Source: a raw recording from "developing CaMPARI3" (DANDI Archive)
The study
CaMPARI is a fluorescent calcium sensor that violet light converts permanently from green to red while calcium is high. It also dims reversibly on binding calcium, the opposite sign to GCaMP. CaMPARI1 and candidate variants were expressed in mice with viral vectors and compared by two-photon imaging of living visual cortex.

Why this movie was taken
It is one of many recordings for comparing variants. Mouse phpV10-6 (P60) received CaMPARI1 variant 10 by retro-orbital injection of a PHP.N-capsid virus. Imaging was at 950 nm, 100 µm deep by the recording's name, during visual stimulation of unrecorded type and timing. Left: fluorescence; active neurons should darken. Right: the same area, with the fall below each pixel's 85th percentile in this clip, in noise units, shown white. The clip runs 0 to 59.6 s in 150 frames, each averaging 12 raw frames (0.4 s), and is smoothed in time and space. It is a 172x172 px crop enlarged 2-fold; scale not recorded. Crop and excerpt were chosen from the authors' traces, not at random. Motion and bleaching are uncorrected; noise, movement, bleaching, stray light or vessel shadows can also appear on the right.

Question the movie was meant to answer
Does this variant's fluorescence change in cells during visual stimulation, and if so where and when?

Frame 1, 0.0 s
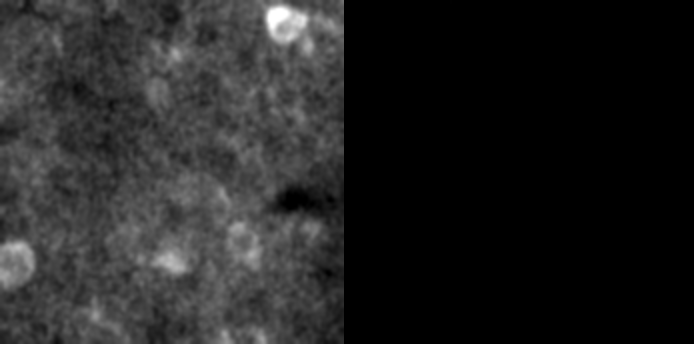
Neurons in the superficial visual cortex of a living mouse are carrying CaMPARI1 variant 10, delivered through the blood by a PHP.N-capsid virus. At 100 µm, the plane probably lies near the border of layers 1 and 2. Several cell bodies glow as rings around a dimmer centre, as expected if the sensor fills the cytoplasm but is largely kept out of the nucleus. Two are bright, and others are fainter because of lower expression, a different focal depth or perhaps higher resting calcium. The hazy tissue between them is probably neuropil, the mesh of dendrites and axons, and the dark elongated gap right of centre is probably a blood vessel, which holds no sensor.

When a neuron fires, voltage-gated channels admit calcium, which pumps, exchangers and buffers then clear. Calcium binding to the sensor's calmodulin domain dims its green form, so an active cell should darken and then recover. The experiment asks whether visual drive makes these cells do so.

For now, no cell registers a drop: the fall map is empty, so fluorescence is near its high level for this clip everywhere. That fits low calcium, but with bleaching uncorrected, early frames would also be brightest, so quiet is not proven.

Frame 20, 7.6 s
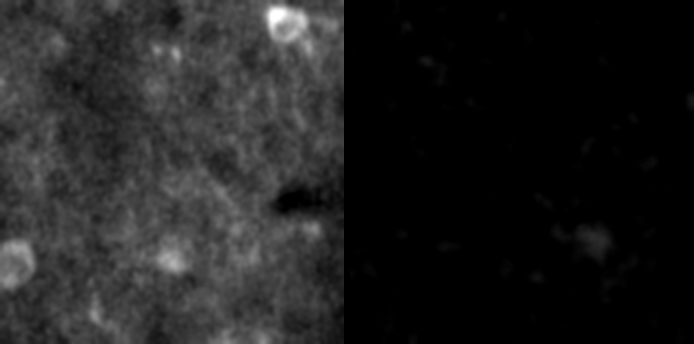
One neuron has probably just begun to fire. The fainter ring-shaped cell beside the presumed vessel kept its sensor signal through 6.4 s, then began to dim after 7.2 s. By 7.6 s its cytoplasm has lost roughly a third of its brightness above the neuropil, and the ring is fading though still traceable. The fall map shows a weak, compact patch, about the size of a cell body, at the same place. Spikes would open voltage-gated calcium channels, and the calcium entering would bind the sensor and dim it on this time scale.

The neighbouring bright cell bodies hold their signal, which argues against a field-wide loss of light or bleaching. Fine processes drift in and out of sharpness through the interval, so a small focal shift remains possible. Recovery while the cell stays in place would strengthen the calcium reading.

The whole field loses about 4% of its signal by 2.4 s, with faint scattered falls, then regains about half by 4.0 s. A shared, reversible change like this suggests tissue settling more than firing. The nearly empty map from 4.0 to 6.4 s cannot rule out slow bleaching, because these early, bright frames help set the baseline. Without stimulus timing, this response cannot be called visually driven.

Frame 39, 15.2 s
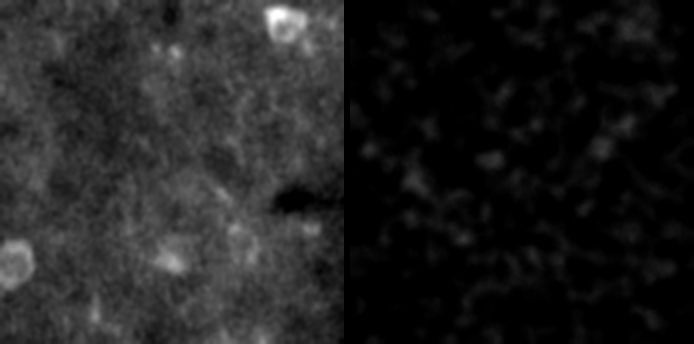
The active neuron beside the presumed vessel completed a calcium transient. It dimmed within little more than a second of onset: by 8.4 s its ring had merged into the neuropil, losing nearly all its brightness above it, and the fall map was strongest, within an area the size of its cell body. It was already brightening at 8.8 s, had regained roughly two thirds by 10.0 s, and showed a clear ring in the same place by 11.2 s, with the remainder returning by about 14 s. That fast fall, slower return and unchanged position favour a brief spike burst over a lasting focal shift or bleaching. Calcium was probably pumped out of the cytoplasm or into internal stores and unbound from the sensor, whose original form is known to release calcium slowly [PMC6202339], though smoothing blurs the exact kinetics.

The other clear cell bodies showed no comparable drop, so the response was cell-specific. At 14.0 and 15.2 s, weak falls are scattered across the neuropil without outlining any cell, as the whole field dims by about 2%. Slight movement or a small loss of light probably explains them better than firing, though diffuse neuropil activity is possible.

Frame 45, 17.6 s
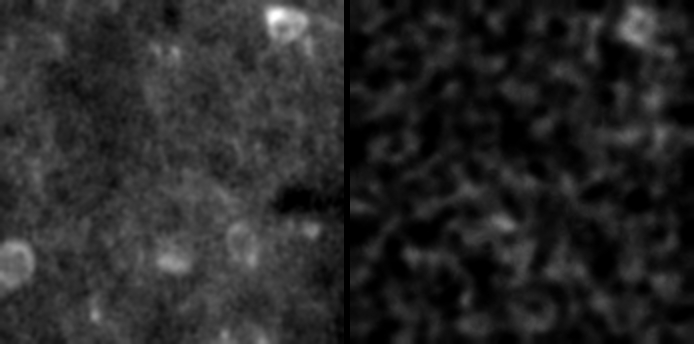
The whole field now loses signal, and the brightest neuron loses more than the rest. The fall map is nearly empty at 15.6 to 16.0 s, then fills from about 16.4 s into a mesh across the field by 17.6 s, as the neuropil dims by about 3%. Many axons and dendrites taking up calcium together, as visual drive or arousal can cause in cortex, would look like this.

A small axial tissue shift is at least as likely: the thin process near the active neuron fades, the bright body beside it changes outline, and the active neuron's own ring sharpens. That neuron shows no second calcium transient. The bright cell at the field's far left dims by about as much as the neuropil, so some shared loss of light also stays possible.

The brightest cell, in the opposite corner, starts to dim by 16.8 s, and by 17.2 to 17.6 s shows a ring-shaped fall matching its cytoplasm. Its excess over the neuropil is already down by about a tenth, so it is probably starting a calcium rise, though it stays bright and movement could contribute. Whether its drop deepens and recovers apart from the neuropil should help distinguish these.

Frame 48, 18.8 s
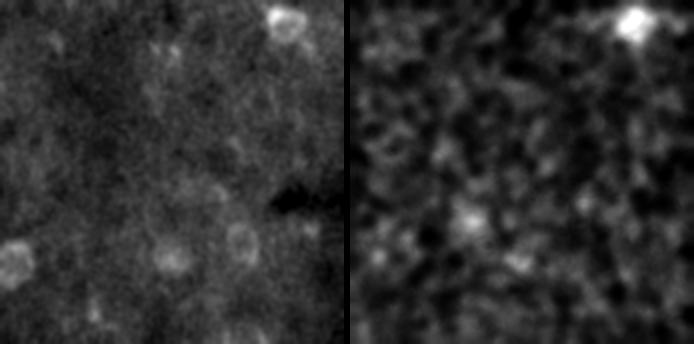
The brightest neuron is now probably in a calcium transient of its own. The ring-shaped fall already present at 17.6 s kept deepening, most steeply to 18.4 s, and was strongest at 18.8 s, filling the area of the cell body. Its thick cytoplasm and its ring dim together while its outline stays in place: the cell body has lost about 10% since 16.0 s, or a fifth of its excess over the neuropil. A weaker fall beside it follows a thin process, perhaps a dendrite sharing the calcium rise. The neuron probably fired a burst, although recovery has yet to be seen and some tissue movement continues.

The neuropil also keeps dimming, by about 4% since 16.0 s, so this response separates from the background by its depth more than by its onset. The earlier active neuron keeps its ring. The neighbouring bright body changes from a bar to a rounder shape and dims as well, so the fall at its lower edge probably reflects a focal shift. A second cell-sized fall grows up and to the left of that body, where no clear soma is visible; it may be a faint neuron or local neuropil.

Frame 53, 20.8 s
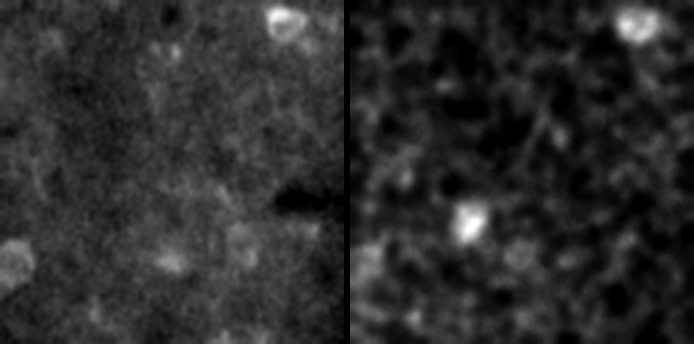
A second, faint neuron probably joins in as the brightest one begins to recover. The fall up and to the left of the bright bar-shaped body shrinks to a narrow streak by 20.0 s, then grows sharply to fill a cell-sized area by 20.8 s. The sensor image shows no clear soma there, but the site turns darker than the neuropil around it, so this could be a dim or slightly out-of-focus cell taking up calcium as it fires. The surrounding neuropil regains only a little signal meanwhile, which favours a local calcium rise, though a focal shift remains possible.

The brightest neuron's fall eases from about 19.2 s but remains strong at 20.8 s, now more ring-like. Its calcium is probably clearing from the cytoplasm more slowly than in the first active neuron.

Tissue movement continues: the bright body returns from round to bar-shaped while the fall on it peaks near 19.6 s and fades. The first active neuron's ring blurs with little fall. The far-left cell dims by about 8% from 16.0 to 20.8 s, twice the neuropil's loss, so it may be taking up some calcium too, but movement is not excluded.

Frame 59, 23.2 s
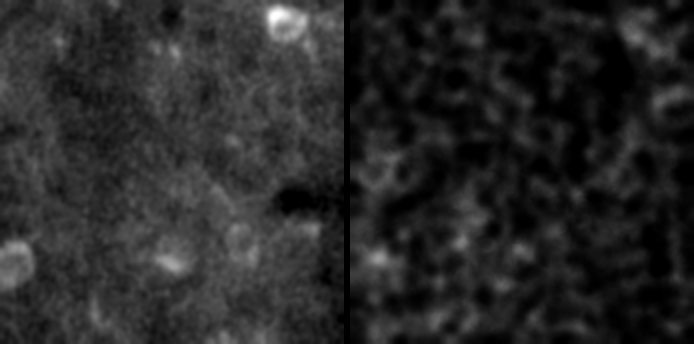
Both active neurons now return toward rest, probably because spiking slowed and calcium was pumped out of their cytoplasm. The faint neuron's fall peaks at 21.2 s, then shrinks steadily and is almost gone by 23.2 s. That cell-sized rise and recovery supports a calcium transient, although no clear soma appears there even after recovery.

The brightest neuron brightens in place at a nearly steady pace from 20.8 s and has regained most of its loss by 23.2 s. This gradual return, over more than four seconds from its lowest point, was slower than the first active neuron's main rebound. Tapering spikes, slower calcium clearance or slow unbinding from the sensor could each produce it. A weak fall lingers along the process beside it, perhaps residual dendritic calcium or movement.

The far-left cell stays dim through 22.0 s, by about a twentieth more than the neuropil over both its rim and centre, then largely recovers by 23.2 s. A weak calcium rise is possible, but its position also shifts slightly. The recoveries overlap while the thin process near the first active neuron sharpens, so tissue returning to focus may contribute. The active cells' different onsets and peaks argue against movement alone.

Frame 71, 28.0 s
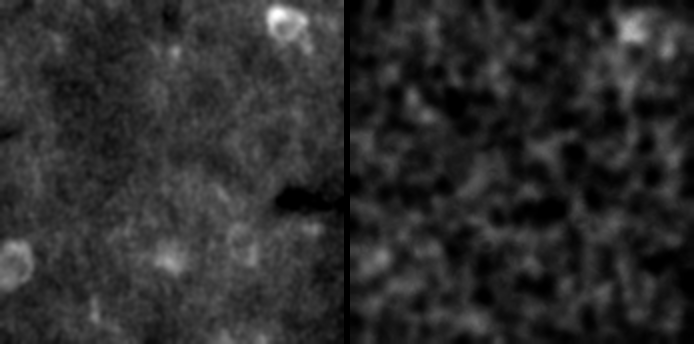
The local network is mostly quiet: no neuron repeats the strong, cell-filling sensor drops seen earlier, so spiking is probably sparse and calcium stays near rest. The first active neuron keeps its ring with no matching fall, and the site of the faint neuron stays quiet, which supports its earlier drop being a completed calcium transient.

The neuropil has not regained the 4% or so it lost between 16 and 19 s, so a mottled fall map now covers the whole field without reporting new activity. A lasting focal shift, a loss of light or a sustained change in network state could have caused that step.

The brightest neuron completes its recovery by about 24.0 s, then loses about a twentieth of its excess over the neuropil by 28.0 s. Its weak fall becomes more compact on the cell body by 27.2 to 28.0 s. A few new spikes could do this, but its ring stays bright, so this is not yet a second transient.

Slow tissue movement competes with that reading. The bar-shaped body rounds again and a dark gap shows more clearly at the field's far-left edge, while the presumed vessel keeps its size. The far-left cell's fall flickers at its edge, again fitting a shift.

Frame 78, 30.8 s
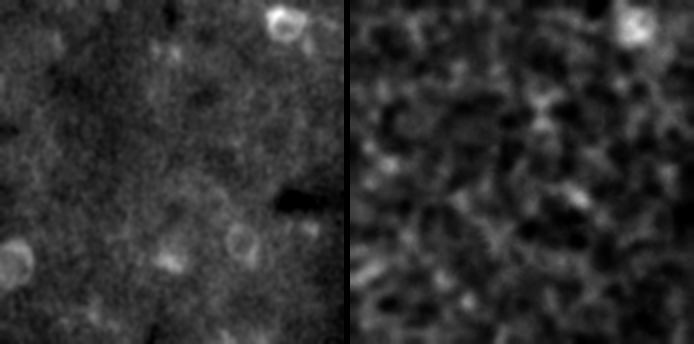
The brightest neuron may be entering a modest second calcium rise. Its fall is patchy over the upper cell body until 28.8 s, fills the cell-body area by 29.6 s, eases slightly, then strengthens again by 30.8 s. The thick cytoplasm and the ring dim by the same fraction without a change of outline. A few extra spikes could produce this by letting calcium into the cytoplasm. The drop is about half as deep as the 18.8 s transient, however, and the ring stays bright.

A focal shift is a serious alternative. The thin process near the first active neuron fades and leaves a small matching fall, while that neuron's ring sharpens and the bar-shaped body flattens again. A faint process also comes into view beside the brightest neuron as the one below it dims. Similar changes at 17.6 s accompanied the start of its first transient, so movement may have contributed then too, though probably not to its full depth.

The far-left cell dims with the brightest neuron, losing about a tenth of its excess over the neuropil between 28.4 and 30.0 s, although its fall stays streaky at the edge. Shared movement or a common drive to both cells could explain that timing. No other cell body shows a cell-filling fall.

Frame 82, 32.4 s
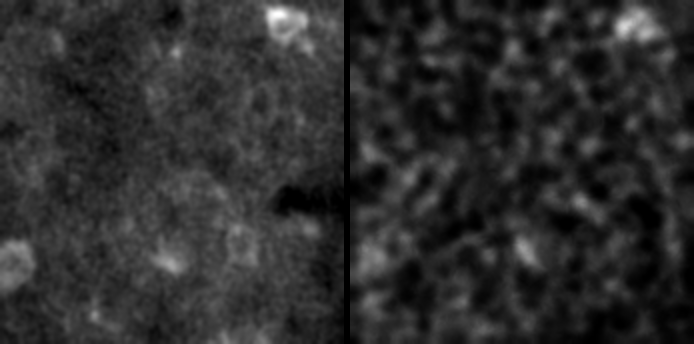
The brightest neuron's modest second calcium rise seems to have crested and begun to ease, as a few extra spikes followed by calcium extrusion would produce. Its fall stays strong and cell-filling from 31.2 to 32.0 s, then turns weaker and patchier by 32.4 s. The cytoplasmic ring never dims as clearly as in its first transient, so any burst was probably smaller.

Tissue movement still confounds this. The thin process near the first active neuron returns and its matching fall fades, while a faint ring-shaped cell comes into view above the presumed vessel. The brightest neuron's fall outlasts most of that process's fall, which weakly favours some real calcium signal.

The far-left cell's edge streak broadens into a modest patch over part of the cell by 31.6 to 32.0 s, then weakens. Its ring also looks less distinct, so a small calcium rise or a shift could explain it. The fall beside the bar-shaped body grows as that body tilts, which fits movement better. The first active neuron stays without a matching fall.

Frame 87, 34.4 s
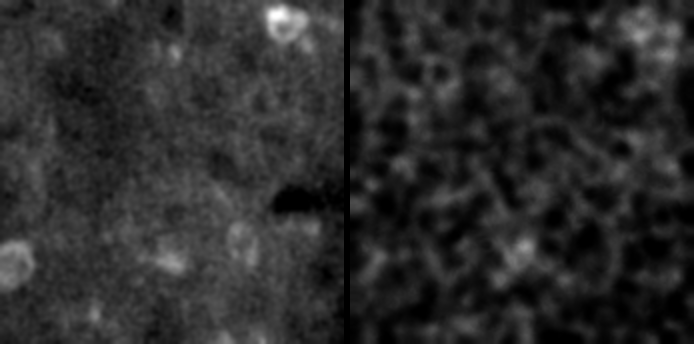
The brightest neuron's calcium is probably returning toward rest after its modest second rise. Its fall lingers at a moderate level, briefly becoming more compact at 33.6 s, then weakens and breaks up by 34.4 s as its ring looks brighter and clearer in place. The uneven decline could reflect a few late spikes before extrusion wins, but the 33.6 s bump is too close to the flicker to count as another burst. A weak fall remains along the adjoining process.

The bar-shaped body gains a compact fall over its upper part from 33.6 s. It rounds and then flattens again while staying bright, so a focal shift explains this better than firing.

The far-left cell's patch fades while its ring sharpens, leaving its possible calcium rise unconfirmed. The first active neuron's ring also sharpens without a matching fall, and the process near it stays visible. Better focus may therefore contribute to the brightest neuron's recovery too.

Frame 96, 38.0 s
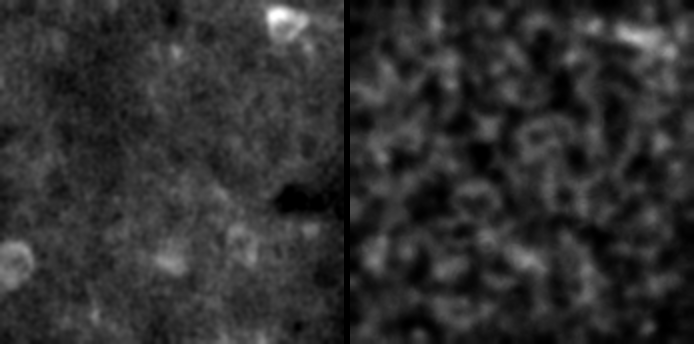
The brightest neuron finishes recovering from its modest second drop, and no neuron produces a convincing new calcium transient, so spiking probably remains sparse. Its excess over the neuropil is back by 35.2 s and then stays level through 38.0 s. The fall left on it contracts to a streak across the lower cell body by 35.6 to 36.0 s, weakens by 36.8 s, then strengthens at 37.6 to 38.0 s as its outline turns from round to triangular. Calcium filling the soma should dim the whole cytoplasm, as in the drop from 29.6 s, so a shifting slice through the cell explains this streak better than renewed firing, though a small calcium rise could be hidden.

The bar-shaped body's fall likewise forms a changing rim and ends as a streak as the body blurs and rounds. The first active neuron's ring softens without a cell-filling fall.

By 38.0 s, weak falls strengthen across the neuropil. A few faint arcs suggest rings around unseen somata, but they barely exceed neighbouring flicker. Movement is likelier than coordinated activity.

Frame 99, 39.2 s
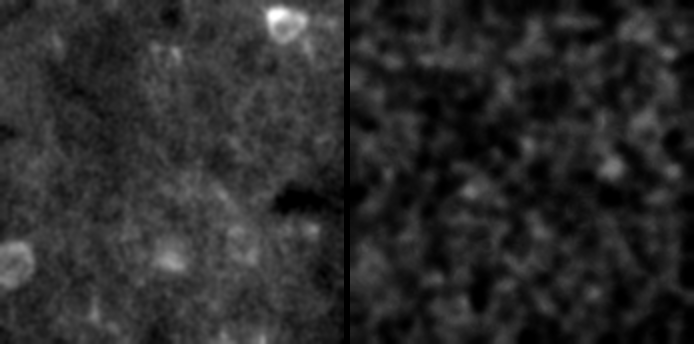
The tissue edges back toward the upper end of its recent range, with no neuron showing a new calcium transient. The neuropil falls ease together from 38.4 s, a regain of less than 1% that leaves the field well below its level before 16 s, and the faint arcs that suggested hidden somata dissolve with them. Axons and dendrites clearing a shared calcium rise could look like this. However, the process near the first active neuron and the one below the brightest neuron sharpen over the same second, so tissue settling back into focus is likelier.

The brightest neuron's streak fades on the same schedule, mostly gone by 38.8 s, while its ring and dim nucleus become clearer in place and its overall brightness hardly changes. Recovering in step with the neuropil supports a shifting slice through this cell over renewed firing.

A small fall just above the presumed vessel appears by 38.8 s and persists at 39.2 s. It is weak, smaller than the earlier somatic responses and matches no clear cell body, so a local process or vessel-edge movement is as plausible as calcium entry.

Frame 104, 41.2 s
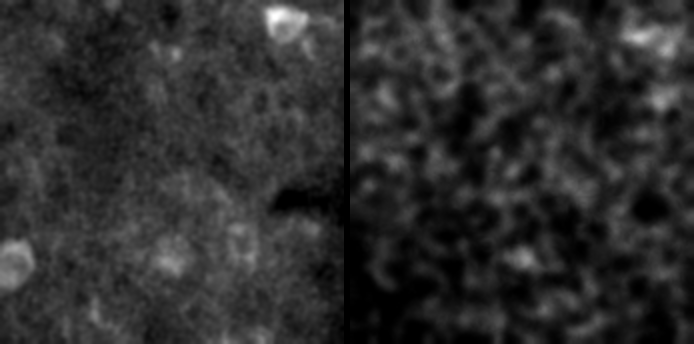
The brightest neuron may be starting another modest calcium rise, but a change in focus explains the signal at least as well. Falls stay weak over it until 40.8 s, then strengthen by 41.2 s along its lower cell body and the adjoining process. Its cytoplasm stays bright while its outline turns triangular and its dim nucleus fills in, much as at 38.0 s; calcium entry should dim the whole ring instead.

The first active neuron's ring sharpens while the thin process near it softens, a pairing also noted at 17.6 and 30.8 s, when falls in the brightest neuron were already under way. The neuropil dims by about 1% from 40.0 s as well. Arousal or body movement could both shift the tissue and drive firing, but that is a guess.

The bar-shaped body gains a compact fall from 40.0 s as it rounds, again fitting movement. Another small fall, below the brightest neuron, grows from 40.4 s without a visible soma. The one above the presumed vessel is gone by 40.0 s, and the far-left cell shows no fall.

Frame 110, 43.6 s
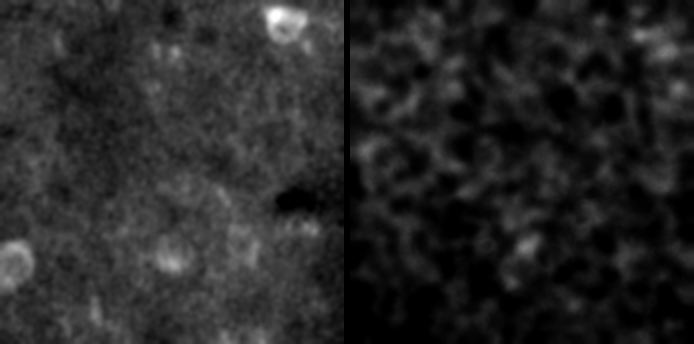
The brightest neuron may have had a third, modest calcium rise that is now mostly cleared. The fall confined to its lower edge at 41.2 s spread over the cell body by 41.6 to 42.0 s, then eased from 42.4 s and was weak and patchy by 43.2 to 43.6 s. At its deepest the cell had lost about 8% of its excess over the neuropil, evenly across the thick cytoplasm and the ring, with the outline, ring and dim nucleus still clear. A brief burst of spikes, followed by calcium extrusion, would produce this even drop and its recovery over about two seconds, so I leaned too heavily on the triangular outline as evidence for a focal shift.

A shared cause is not excluded. The bar-shaped body dims most at 41.6 s and the far-left cell at 42.4 s, each by more than a tenth of its excess, and the neuropil dips by about 1 to 2% before recovering with them. Tissue movement could do this, and so could a common drive. The bar-shaped body flattens while its fall shifts position, and the first active neuron's ring blurs at 43.6 s without a matching fall, which favour movement. The small fall below the brightest neuron loosens into a faint arc around 42.4 s, too weak to identify a cell.

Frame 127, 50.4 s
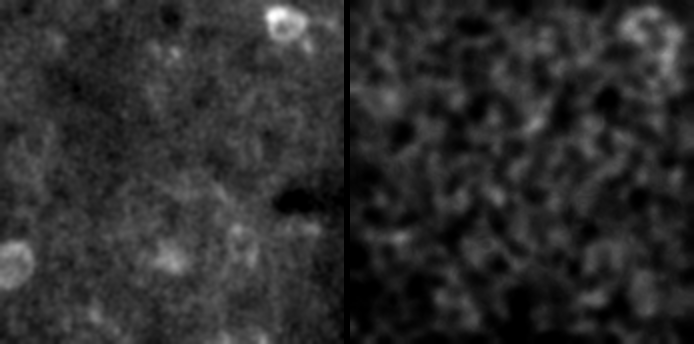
Three cell bodies dim together near 48 s, so a shared cause competes with separate calcium rises. The brightest neuron's fall is scattered at 44.8 to 46.0 s, becomes compact on the cell body by 47.2 s, is strongest at 48.0 s and shrinks to a spot by 49.2 s, as a few spikes followed by calcium extrusion would produce. The drop is less than half as deep as its 18.8 s transient. By 50.4 s a weak ring-shaped fall has returned with a strip along the adjoining process. A new calcium rise is possible, but its cytoplasm stays bright.

The first active neuron loses over a tenth of its excess over the neuropil at 47.6 to 48.0 s, with a weak arc of fall and a less distinct ring. The far-left cell, nearly clear of falls before this, dims by about a tenth over the same second. All three recover by 49.2 s. A brief focal shift would link them; so would a small, shared volley of spikes, and neither cell repeats a strong transient.

The fall beside the bar-shaped body is nearly gone by 44.8 s. Weak neuropil falls spread across the field by 50.4 s without outlining somata, as the field dims by about 1%, to a level it has reached and left before. That fits movement better than coordinated activity.

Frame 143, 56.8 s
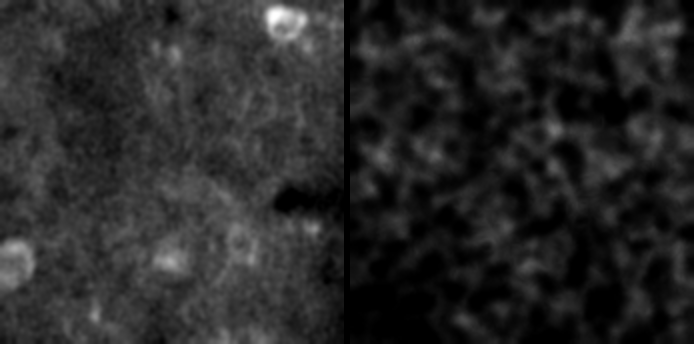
The brightest neuron's possible new calcium rise at 50.4 s proves brief and modest, and the local network is otherwise mostly quiet. Its fall fills in over the soma and adjoining process, is strongest at 51.2 s and eases from 51.6 s; the cell has recovered by 52.8 s and only faint, shifting patches follow. The loss, about 8% of its excess over the neuropil, matches those near 42 and 48 s and spares neither the thick cytoplasm nor the ring. A few spikes followed by calcium extrusion could produce this, but the far-left cell and the neuropil dip slightly at the same time, so tissue movement remains a serious alternative.

The first active neuron keeps a recognisable ring without a cell-filling fall, and the far-left cell shows no strong one, so neither seems to have fired a strong burst. A thin, line-shaped fall above the presumed vessel stands out at 52.4 s but is gone by 53.6 s. It could be calcium in a dendrite or axon, though a vessel-edge shift or noise is as plausible.

Weak neuropil falls keep changing pattern and are sparser by 56.8 s. The field's average signal has stayed within about 1% of one level since 19 s, so bleaching contributes little here and movement or noise is likelier.

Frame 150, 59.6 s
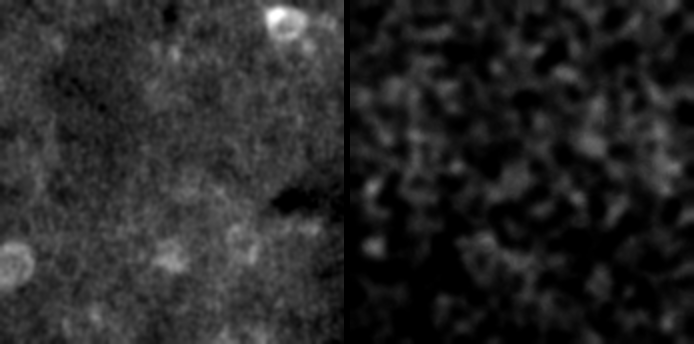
The local network ends the clip mostly quiet, with no neuron in a new cell-filling calcium transient. The brightest neuron's lingering falls fade into the background by about 58.8 s while its ring stays bright, so its calcium is probably back near rest. The first active neuron's ring softens by 59.6 s without a matching fall, as the thin process near it fades and the bar-shaped body beside it changes outline, again suggesting tissue movement. A small fall above the presumed vessel builds from 58.8 to 59.6 s, but it is weak and matches no clear soma. The far-left cell dims over the last second, with a spot at its edge in the last frame, too late for any recovery to be judged.

Over the minute, variant 10 therefore reported strong, reversible drops in the first active neuron near 8.4 s and the brightest near 18.8 s, with a probable third in a faint neuron near 21.2 s. The later rises remain tentative, because several coincide with dips in other cells and the neuropil. Sparse, staggered firing is the likeliest cause of the strong drops, but without stimulus timing it cannot be tied to vision.

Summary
Neurons in mouse visual cortex carry CaMPARI1 variant 10 in their cytoplasm. Spiking opens calcium channels; the calcium binds the sensor and dims it, and pumps, exchangers and buffers then restore rest and brightness. Here the ring-shaped neuron beside the presumed vessel began to dim after 7.2 s, was lowest at 8.4 s, when it merged with the neuropil, and had mostly recovered by 11.2 s. The brightest neuron dimmed from about 16.8 s, was lowest at 18.8 s, with a fifth of its excess over the neuropil lost, and returned gradually by about 24 s. A faint site with no clear soma was lowest at 21.2 s and nearly clear by 23.2 s, probably a third neuron. The brightest neuron then showed drops about half as deep or less near 30 to 32, 42, 48 and 51 s; these are only possible calcium rises, because other cells and the neuropil often dimmed with them. The whole field also dimmed by about 4% between 16 and 19 s and stayed there, so later mottled falls mostly reflect that step plus movement and noise. Strong activity looked sparse and staggered.

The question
The movie answers this partly. Variant 10's fluorescence does change in cells: two neurons dim strongly and recover in place. The frames from 7.6 to 11.2 s show this beside the presumed vessel, with 8.4 s the clearest, and those from 16.8 to 24.0 s show it in the brightest neuron, with 18.8 s the clearest. The frames from 20.0 to 23.2 s support a probable third cell. Different onsets and recoveries argue against bleaching or light loss as the cause of these three drops, although the brightest neuron's began as the whole field dimmed. Later falls, such as those at 30, 42 and 48 s, are confounded by dips shared between cells. Without stimulus timing, none can be called visually driven, and one selected crop cannot rank variants.

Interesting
1. The first neuron fell in little more than a second and regained about two thirds in the next 1.6 s, while the brightest neuron took about five seconds to recover. Sustained or tapering firing, a different cell type, or stronger calcium buffering by more sensor could explain this; slow calcium release by CaMPARI1 [PMC6202339] may lengthen both. I am confident of the different durations but not of the cause. Cell-attached recording with cell-type markers and matched expression could test it.

2. The brightest neuron's weaker drops dimmed its thick cytoplasm and its ring by similar fractions without clear reshaping, as calcium would, yet the far-left cell dimmed at about the same times, and other cells sometimes did too. Shared visual or arousal drive could do this, and so could axial movement. Confidence is low. Motion-corrected repeats with stimulus timing and a calcium-insensitive reference protein would separate these.

3. The field-wide loss of signal from 16 to 19 s, concentrated in about three seconds and followed by 40 s without further decline, is unlike steady bleaching. A lasting focal shift, a loss of light or a sustained neuropil calcium rise with a change of state are all possible, and its overlap with the brightest neuron's transient may be chance. This is a guess. Recording running and pupil size during fast volumetric imaging could test it.

